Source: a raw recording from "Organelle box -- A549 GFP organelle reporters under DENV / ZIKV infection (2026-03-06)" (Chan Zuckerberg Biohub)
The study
Live A549 human lung adenocarcinoma cells, each well carrying one GFP-tagged organelle marker, were imaged in 3D every 6 hours on a spinning-disk confocal, either uninfected (two replicate wells) or infected with Dengue or Zika virus. With this marker there are 17 uninfected, 9 Dengue and 9 Zika fields; fields of one well may overlap and are not independent replicates.

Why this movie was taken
It is one uninfected control field, from well B3, for comparison with the infected wells; no virus was added. Left: GFP-tagged VPS35, a marker for retromer / endosomes, as a maximum projection that may not span the whole cell depth, shown with gamma 0.7 and fixed contrast; the brightest parts can saturate. Right: label-free phase of the same field, one plane. There is no nuclear, membrane or infection marker on show. Scale 0.353 µm per pixel. Only 4 frames, at 0, 6, 12 and 18 h after the first, so cells can move, divide or detach unseen between frames. Bleaching, drift and focus were not corrected. The field was not chosen for what it shows and may be uneventful.

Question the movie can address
How do the VPS35 signal and the cells' shape, number and arrangement compare across 18 h without virus?

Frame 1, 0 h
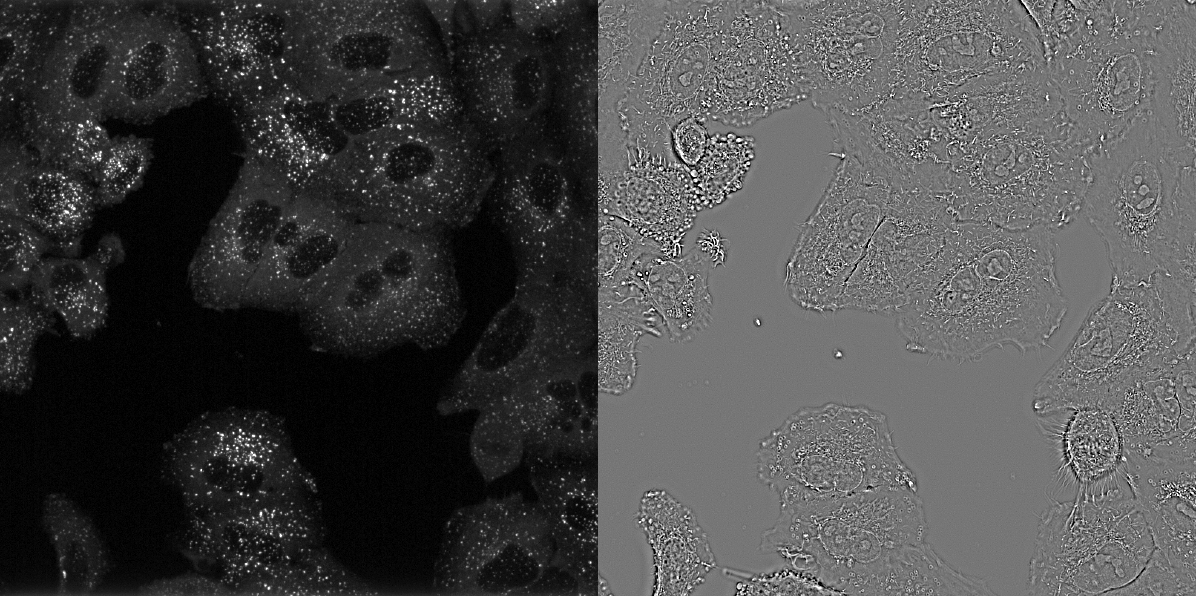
These A549 lung carcinoma cells carry GFP-tagged VPS35, the core subunit of retromer. In cells generally, retromer cycles between the cytosol and endosomes, where Rab7 and sorting nexin 3 recruit it [PMC5105194]. There it gathers receptors and transporters into tubules bound for the Golgi or plasma membrane, sparing them from lysosomal breakdown. Bright puncta therefore report endosomes carrying retromer, and the diffuse haze is probably the unbound pool. No virus was added, so the movie tests how much this pattern and the monolayer vary on their own over 18 h.

At the start, retromer is on many separate endosomes in most cells. Some cells, such as the upper of two stacked at the lower edge of the gap, crowd them beside the nucleus, as expected if dynein draws endosomes toward the microtubule-organizing centre; others scatter them or carry few. Nuclei stand out as areas lacking the haze, several of them lobed or split into unequal parts, and spots over them probably lie above or below in the projection.

The cells form flat, spread sheets around open substrate, with room to migrate and divide. One cell on the right-hand side of the gap is probably in mitosis: it is rounded on retraction fibres, its retromer puncta are few and dispersed, and in place of a nucleus the haze shows only a faint darker bar, as a metaphase plate would leave. Knobbly cells at the left border may be blebbing or stressed, and their VPS35 puncta are dense.

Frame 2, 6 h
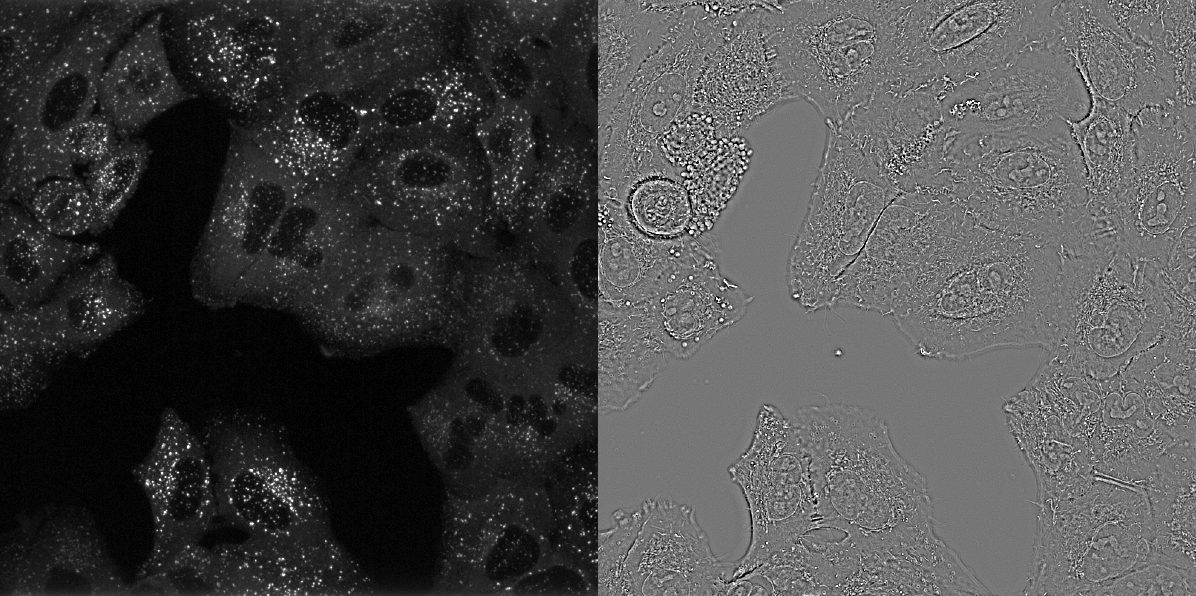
Over these 6 h the uninfected sheets spread and rearrange while VPS35 stays on separate endosomes, so retromer remains membrane-bound as cell shape changes. Central and right-hand cells meet and close the upper part of their cleft, up to about 20 µm wide, and the lower left-hand cells advance roughly 10 µm into the open space, probably by actin-driven lamellipodia. Bare substrate falls from about 31% to 24% of the field.

The rounded cell with retraction fibres is gone, and flat cells with two additional lobed nuclei lie where it stood, so it most likely divided and respread.

Two more cells now appear to be in mitosis at the left. One is smooth and round, with dispersed VPS35 puncta and a dark bar through its middle that excludes both puncta and haze, as expected for a metaphase plate and spindle region; it lies where a flat cell had crowded its endosomes. Above it, a cell that had a clear nucleus has drawn in to an angular shape and its haze has flooded the nuclear area except for an irregular patch, suggesting the envelope has broken down and the chromosomes are gathering.

The two cells at the lower edge now lie side by side, one with endosomes clustered beside its nucleus and the other more scattered. They are probably the two that were stacked there before, since their nuclei are not smaller. The knobbly, blebbed cells persist beside the round one.

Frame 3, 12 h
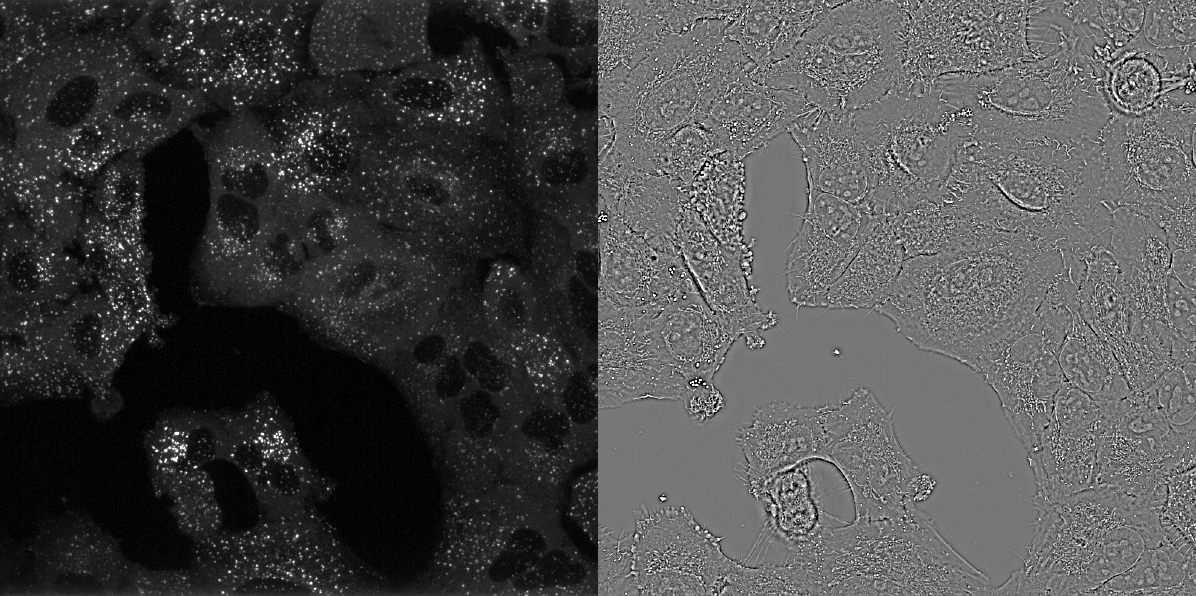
Division now adds cells inside the sheets as well as migration at their edges. At the free edge of the central sheet, two cells that each had one nucleus, with a side lobe, have become four nuclear groups with new cell borders between them; two divisions, completed between frames, are the likeliest cause. The new nuclei further from the edge are lobed or crescent-shaped, and fine VPS35 puncta gather beside all four. The two left-hand cells judged mitotic are gone, replaced by flat cells with nuclei, which fits division or respreading; detachment was not excluded.

A large cell at the top edge is probably in metaphase: it has lost its nuclear void, its puncta are evenly dispersed and a darker band crosses it. Another cell has rounded at upper right, and below the lower-edge pair a two-lobed cell on retraction fibres has dispersed puncta and no nuclear void, suggesting late mitosis, though retraction is possible. Bare gaps have opened beside the top and two-lobed cells, probably as they drew in, so the total bare area falls only from about 24% to 21%.

The left-hand sheet advances by up to about 20 µm, while the facing central edge moves several micrometres near its top and hardly at all below. The right-hand margin fills its notch and becomes a smooth arc, probably through spreading and edge tension. A blebbed cell persists at the left border; at its lower corner a knob holds diffuse VPS35 with few puncta, as expected if a bleb fills with cytosol faster than endosomes enter.

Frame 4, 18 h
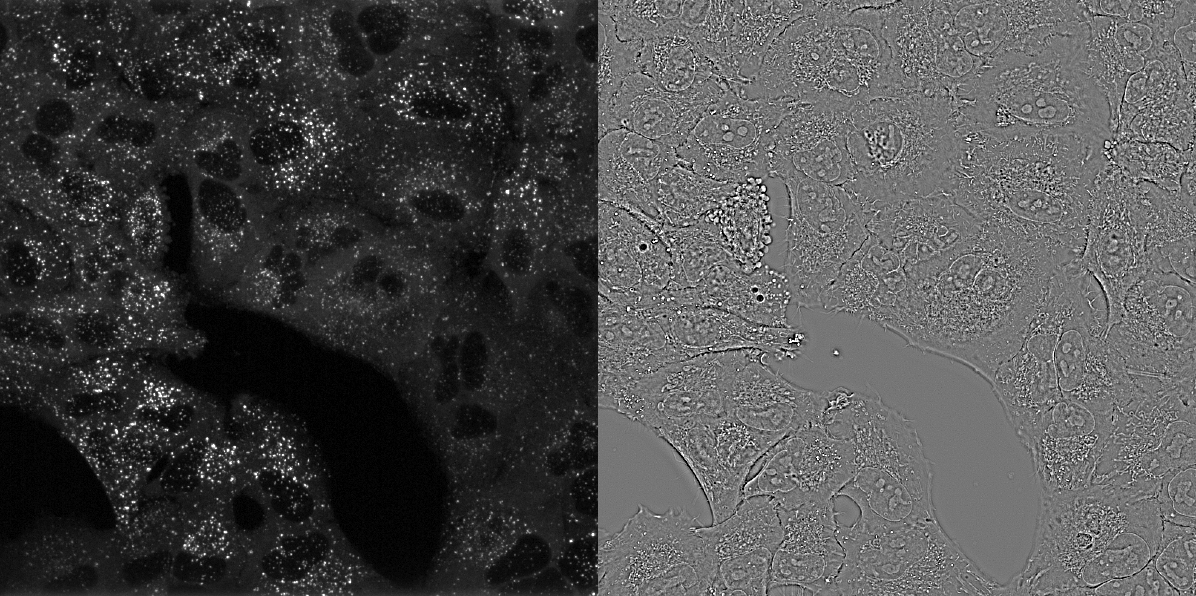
The left-hand sheet and the lower cells have met and joined, bridging the open channel and cutting the bare substrate into separate pockets; about 12% of the field is now bare, down from 21%. Lamellipodial crawling probably drove this, while the smooth, concave edge of the lower-left pocket suggests tension from a contractile actin cable, the mode that MDCK sheets favour at concave edges [PMC12527913]. Above the bridge the slit closes from both sides, the left-hand and central edges each moving about 6 to 10 µm. The right-hand arc barely moves.

Where the metaphase-like cell stood at the top edge, two nuclei now lie against each other, one notched and one lobed, so it probably divided. The compact two-lobed cell and the rounded upper-right cell are also gone, with flat cells and nuclei in their places. Lower down, more nuclei are visible; division and respreading fit, though immigration may also contribute and no division was seen in progress.

One left-border cell is compact and heavily blebbed, with VPS35 puncta crowded over its body and mostly haze in its blebs. Similar blebbed cells were at this border in every earlier frame, so a lasting stressed or blebbing state fits better than brief mitosis, and early death is not excluded.

Elsewhere retromer stays on discrete endosomes, clustered in some cells and scattered in others. Puncta per covered area are about 10% denser than at 12 h and the brighter ones about 20% denser, most clearly in the left and lower cells, a modest change beside the differences between cells.

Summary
Retromer, the complex built around VPS35, is recruited from the cytosol to endosomes, where in cells generally it sorts receptors toward the Golgi or plasma membrane and away from lysosomes. In these uninfected A549 cells, VPS35 stayed on discrete endosomes above a diffuse, probably cytosolic haze while the culture filled in. Bare substrate fell from about 31% of the field at 0 h to 24%, 21% and 12% at 6, 12 and 18 h. By 6 h central and right-hand cells had closed the upper part of their cleft; by 12 h the left-hand sheet had advanced and the right-hand margin had become a smooth arc; by 18 h the left-hand and lower cells had joined, splitting the bare area into pockets. Division probably contributed alongside crawling. Cells lacking a nuclear void appeared at 0, 6 and 12 h, several with a dark bar like a metaphase plate, and were replaced by flat cells with nuclei in the next frame. Two central cells became four nuclear groups between 6 and 12 h. No division was caught in progress, and detachment was not excluded for every rounded cell.

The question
The movie answers this partly. All four frames show punctate VPS35 with strong cell-to-cell variation: some cells cluster endosomes beside the nucleus and others scatter them. Detected puncta stayed at about 53 to 59 per 1,000 µm² of covered area, so most of the extra puncta at 18 h reflect more cell cover; the brighter ones rose from about 17 to 23, most in the left and lower cells. Two other uninfected fields, one from this well, also kept a nearly steady density (about 48 to 54) as their bare area shrank. Shape and arrangement changed clearly, from separated sheets to a nearly continuous layer. Cell number very probably rose, since new nuclei appear where single cells stood, but lobed nuclei, movement across the field edge and 6 h gaps prevent a reliable count. One uncorrected field cannot establish the normal range or a difference from infected wells.

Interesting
1. Differences in retromer pattern may persist within cells. An upper-central cell, apparently the same one, keeps dense perinuclear puncta at all four times, roughly 1.5 to 2 times as many per area as the central cells below it, which stay sparser even after they seem to divide. This could reflect stable, inherited differences in tagged VPS35 level or endosome content. Confidence is moderate; frequent imaging with cell tracking, plus staining for total VPS35 and Rab7, would test it.

2. Several central and right-hand cells have lobed or multiple nuclear voids, seen from 0 to 18 h, and some nuclei that appear after a probable division are themselves lobed. Failed cytokinesis or aberrant chromosome segregation could produce them. The irregular shapes are fairly certain, the cause is not; DNA and lamin labels with time-lapse through mitosis would distinguish multinucleate cells from lobed nuclei.

3. Knobbly, blebbed cells rich in VPS35 puncta recur at the left border at 0, 6, 12 and 18 h, shifting only several micrometres per frame while neighbouring cells advance. One of them may be the same long-lived cell, which would argue against rapid death; confidence is low to moderate. Minute-scale imaging with annexin V, a caspase reporter and a membrane-integrity dye would separate stable blebbing from death.

